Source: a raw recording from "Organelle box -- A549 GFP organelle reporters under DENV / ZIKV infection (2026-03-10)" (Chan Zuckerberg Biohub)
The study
Live A549 human lung adenocarcinoma cells, each well carrying one GFP-tagged organelle marker (NPM1, H2BC21, ACTB, SLC3A2 or G3BP1), were imaged in 3D every 6 h on a spinning-disk confocal, in two uninfected wells, a Dengue-infected well and a Zika-infected well.

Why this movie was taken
It is one of 16 Zika fields with the NPM1 marker, part of a systematic collection comparing organelles with and without infection; it was not chosen for what it shows. Left panel: GFP-tagged NPM1, a nucleolus marker, as a maximum projection that may not span the whole cell depth (gamma 0.7, fixed contrast; the brightest parts can saturate). Right panel: label-free phase of the same field, one plane, reconstructed from brightfield. Scale 0.353 µm per pixel. Only 4 frames, at 0, 6, 12 and 18 h after the first; filming began a few hours after virus was added, exact delay and dose not given. No channel reports which cells are infected. Cells can move, divide or detach unseen between frames. Bleaching, drift and focus are uncorrected. Fields of one well may overlap and are not independent replicates.

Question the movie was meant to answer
In a Zika-exposed well, do the NPM1 signal, the nuclei, and the shape, texture or number of cells change over 18 h, and if so how, compared with uninfected and Dengue wells?

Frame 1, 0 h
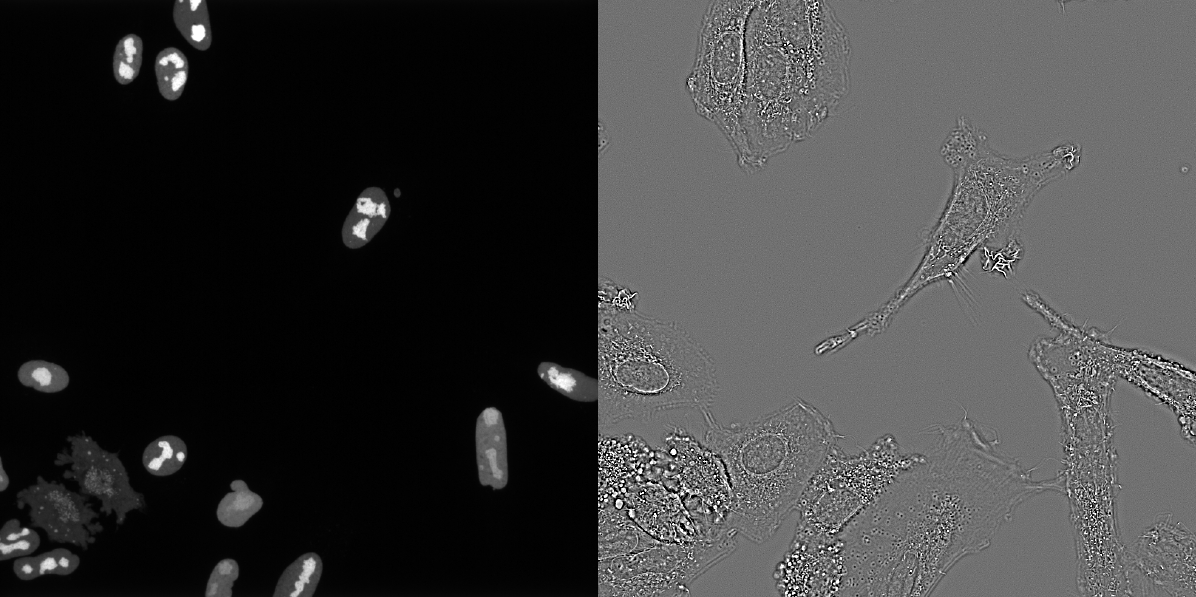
NPM1 normally cycles between the nucleoplasm and the granular component of the nucleolus, the outer phase of this condensate, where ribosomal subunits are assembled. The tagged protein therefore reports nucleolar organisation in these A549 cells. Zika replicates on ER membranes in the cytoplasm, so any nucleolar change would probably reflect host stress, altered rRNA synthesis or viral proteins entering the nucleus.

Most cells now look organised for ribosome production: NPM1 fills one to several compact or irregular nucleoli above a dimmer nucleoplasmic pool, and phase shows sparse, mostly spread cells. Two neighbours at the lower left are probably sisters just leaving mitosis. Their NPM1 is spread through ragged-edged cytoplasm, with fine grains clustered centrally, resembling prenucleolar bodies, and scattered cytoplasmic foci. In dividing cells generally, nucleoli disassemble and NPM1 is re-imported as they rebuild. Against them, at the field edge, a separate cell is already packed with refractile vesicles.

A few nuclei, including a lobed one and a long one, retain little nucleolar contrast, with NPM1 mostly nucleoplasmic. The lobed nucleus lies in a tapered, granular cell; the vesicle-beaded cell just below it holds another weak nucleus. This could mean stress or ordinary variability. A small NPM1-positive body beside the central nucleus may be a micronucleus. Without an infection reporter, or an image before virus, none of this can be assigned to Zika.

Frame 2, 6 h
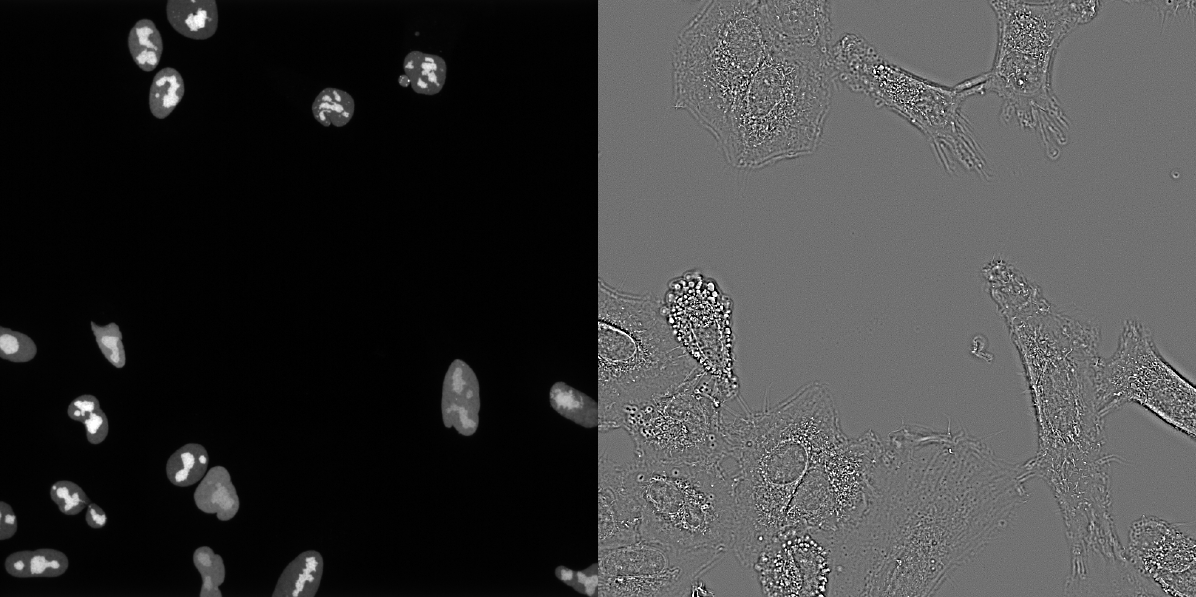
The two lower-left cells leaving mitosis have probably completed nuclear rebuilding. Their cytoplasmic NPM1 and fine grains are gone, and two nuclei near their old places now hold large, bright nucleoli in flat cells, as expected once NPM1 is re-imported and ribosome production resumes. These likely daughters are oddly shaped: one nucleus is deeply bilobed, while the other is joined by a thin NPM1-positive strand to a smaller part. That could be one constricted nucleus or a segregation error; a single frame cannot tell.

The central cell probably also divided. Two rounded nuclei with many small nucleoli, typical of early G1 before fusion, now lie above its old position, in cells linked by a thin process. Faint NPM1 still fills the cytoplasm of both, as expected when re-import after mitosis is unfinished. One has a small satellite, perhaps another micronucleus.

The lobed and long nuclei still show weak nucleolar contrast, which makes recent division a less likely explanation for it. The right-edge nucleus has lost about a third of its contrast, though focus could contribute. A distorted nucleus sits in a contracted, vesicle-rich cell, probably the one first seen at the left edge, now crawled into view. It is probably stressed; Zika remains only one possible cause.

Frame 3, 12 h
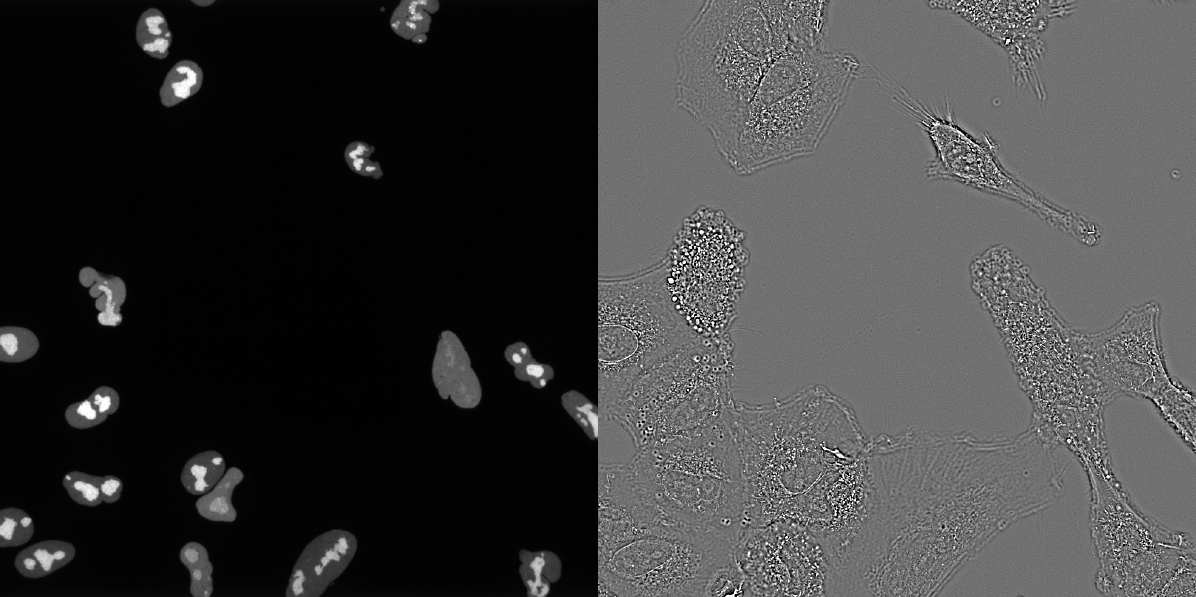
Nuclear shape is failing in some cells while others keep well-organised nucleoli. The vesicle-rich cell at the left has become rounder and crowded with granules. Its nucleus has drawn out into lobes and blebs, with NPM1 in a strap ending in a bright knob. Crowding by vesicles or a weakened lamina and cytoskeleton could do this. In other cells Zika produces ER-derived vacuoles [PMC6971992] and gathers cytoskeletal filaments around the nucleus [PMC10766649], but that is only a candidate here.

The long nucleus has released most of its remaining nucleolar NPM1 into the nucleoplasm: nucleolar contrast falls by about a third while total signal stays within a few per cent and the nucleus enlarges by about a tenth. That argues for redistribution rather than bleaching, and NPM1 dispersal is a hallmark of nucleolar stress [PMC5133708]. The lobed nucleus has bent and remains weakly contrasted.

The probable central sisters have separated. One is polarised, its nucleus smaller and notched and its smallest nucleolar specks gone, consistent with fusion in G1. The other, at the top edge, is already densely granular with a lobed nucleus. At the right, two nuclei with bright nucleoli stand where one was visible; division and arrival are both possible.

The lower-left nucleus that looked strand-linked is now one broad, shallowly constricted body, so its shape need not reflect faulty segregation.

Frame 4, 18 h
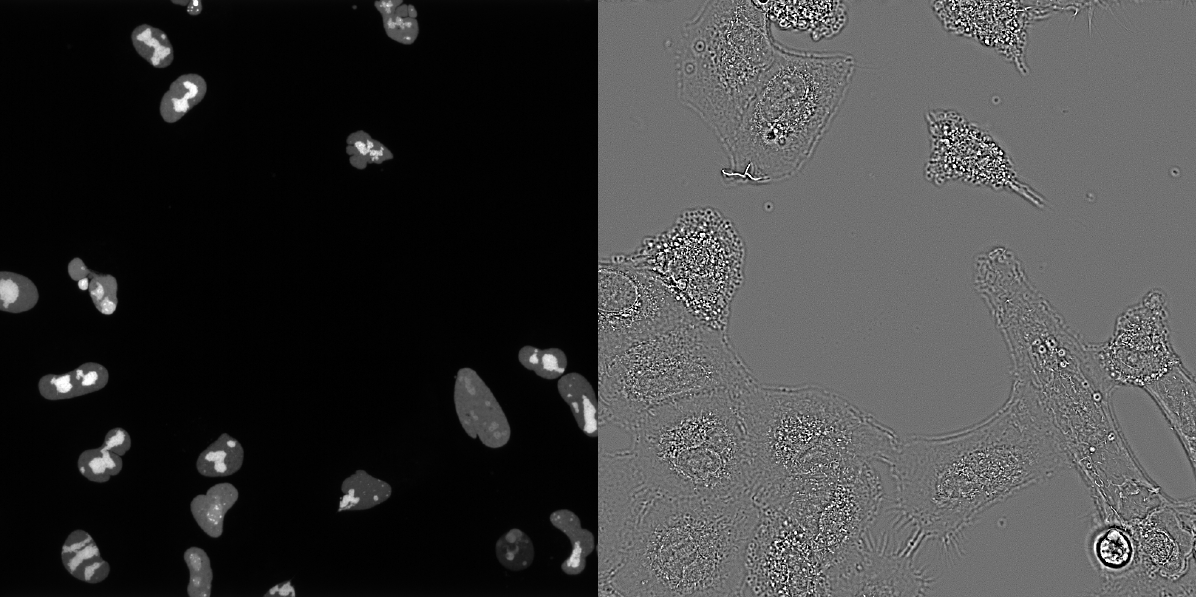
The large spread cell at the bottom has probably divided. Its one nucleus, about twice the usual area, is replaced by two smaller ones whose tapered tips point at each other, with NPM1 faint in the cytoplasm of the upper daughter, as after mitotic exit. The facing tips suggest a chromatin bridge pulled on both nuclei, though no strand is visible.

Elsewhere contraction and nuclear deformation spread, yet most cells keep compact nucleoli. The polarised central cell has shortened its processes and filled with granules, its nucleus scalloped around irregular nucleoli; its probable sister at the top edge stays granular and lobed. The left-hand vesicle-rich cell's nucleus is pinched further: an NPM1-dense body sits between a nearly detached lobe and the main part. That cell has re-spread slightly, so it is not simply rounding up to die. A cell near the right edge has also become granular, though its nucleoli stay bright.

The lobed nucleus is now studded with small bright foci, suggesting reorganised NPM1. The long nucleus stays nearly uniform although its cell is smoother, so nucleolar loss and granularity are separable. A nucleolus runs through the lower-left constriction, supporting one continuous nucleus. Near the lower right, a rounded, refractile cell about 14 µm across, with dim NPM1, is probably dying, though mitosis is possible. Nothing here shows which of these cells are infected.

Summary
NPM1 condenses with rRNA-processing factors in nucleoli, so its distribution reports how ribosome production is organised. Cells keep dividing in this field. At 0 h two lower-left sisters are leaving mitosis, with NPM1 spread through their cytoplasm and in fine central grains; by 6 h two nearby nuclei have bright nucleoli. The central cell probably divided by 6 h, giving two nuclei with many small nucleoli and faint cytoplasmic NPM1. The large bottom cell probably divided between 12 and 18 h.

Other cells deteriorate. Both presumed central daughters become granular with lobed or scalloped nuclei, one by 12 h and the other by 18 h. The left vesicle-rich cell, probably already present at the field edge at 0 h, has a lobed nucleus at 12 h that is nearly split by 18 h. The long nucleus disperses its nucleolar NPM1 mainly between 6 and 12 h. Many cells stay spread and nucleolated, so the response is cell-specific.

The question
NPM1 signal: most nucleoli stay bright. Weak nucleoli do not become commoner: 16 of 45 nuclei at 0 h and 18 of 62 at 18 h across three Zika fields including this one, against 2 of 20 and 5 of 39 in two uninfected fields and 4 of 8 and 9 of 16 in one Dengue field. The Zika-uninfected gap exists from the first frame, so early infection or a difference between wells could explain it.

Nuclear shape: strongly indented or lobed outlines rise in the Zika fields from 4 of 45 (two are the mitotic cells here) to 19 of 62, but reach only 4 of 39 at 18 h in the uninfected fields (6 of 26 at 6 h) and 4 of 16 with Dengue. This is suggestive, but counts depend on the outline threshold and all Zika fields share one well.

Cell texture and number: granularity increases in several cells, but an uninfected field also has contracted, granular cells with weak, lobed nuclei at 0 h, so this appearance is not specific to Zika. Nuclei here rise from roughly 16 to 20 through probable divisions and migration. One rounded cell at 18 h is probably dying, though mitosis is not excluded. Without an infection reporter or replicate wells, none of this can be attributed to Zika.

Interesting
1. The long nucleus keeps its total NPM1 and enlarges by about a quarter over 18 h while its nucleolar contrast falls from 2.5 to about 1.6. This is redistribution, not bleaching, and could be nucleolar stress with reduced rRNA synthesis. In Zika-infected rat neural progenitors, nucleolar NPM1 falls about 40% relative to nucleoplasm [PMC5709411]. I am sure of the NPM1 change, much less of its cause. EU labelling, fibrillarin and UBF staining, and a viral antigen stain in the same cell would test it.

2. Nuclei lobe and scallop inside contracted, granule-filled cells. Vesicle crowding, cytoskeletal force or a weak lamina could deform them. The association is moderately convincing but rests on few cells and also occurs without virus. Lamin, ER and viral envelope imaging every few minutes, with mock-infected controls, would show which comes first.

3. Division may be error-prone. A small NPM1-positive body accompanies the central nucleus at 0 h, a satellite adjoins one presumed daughter's nucleus at 6 h, and the bottom cell's daughters taper toward each other at 18 h, as if joined by a bridge. Ordinary A549 chromosomal instability could explain both. Confidence is low, because lineage was not followed. DNA, lamin and centromere markers with continuous tracking would test it.

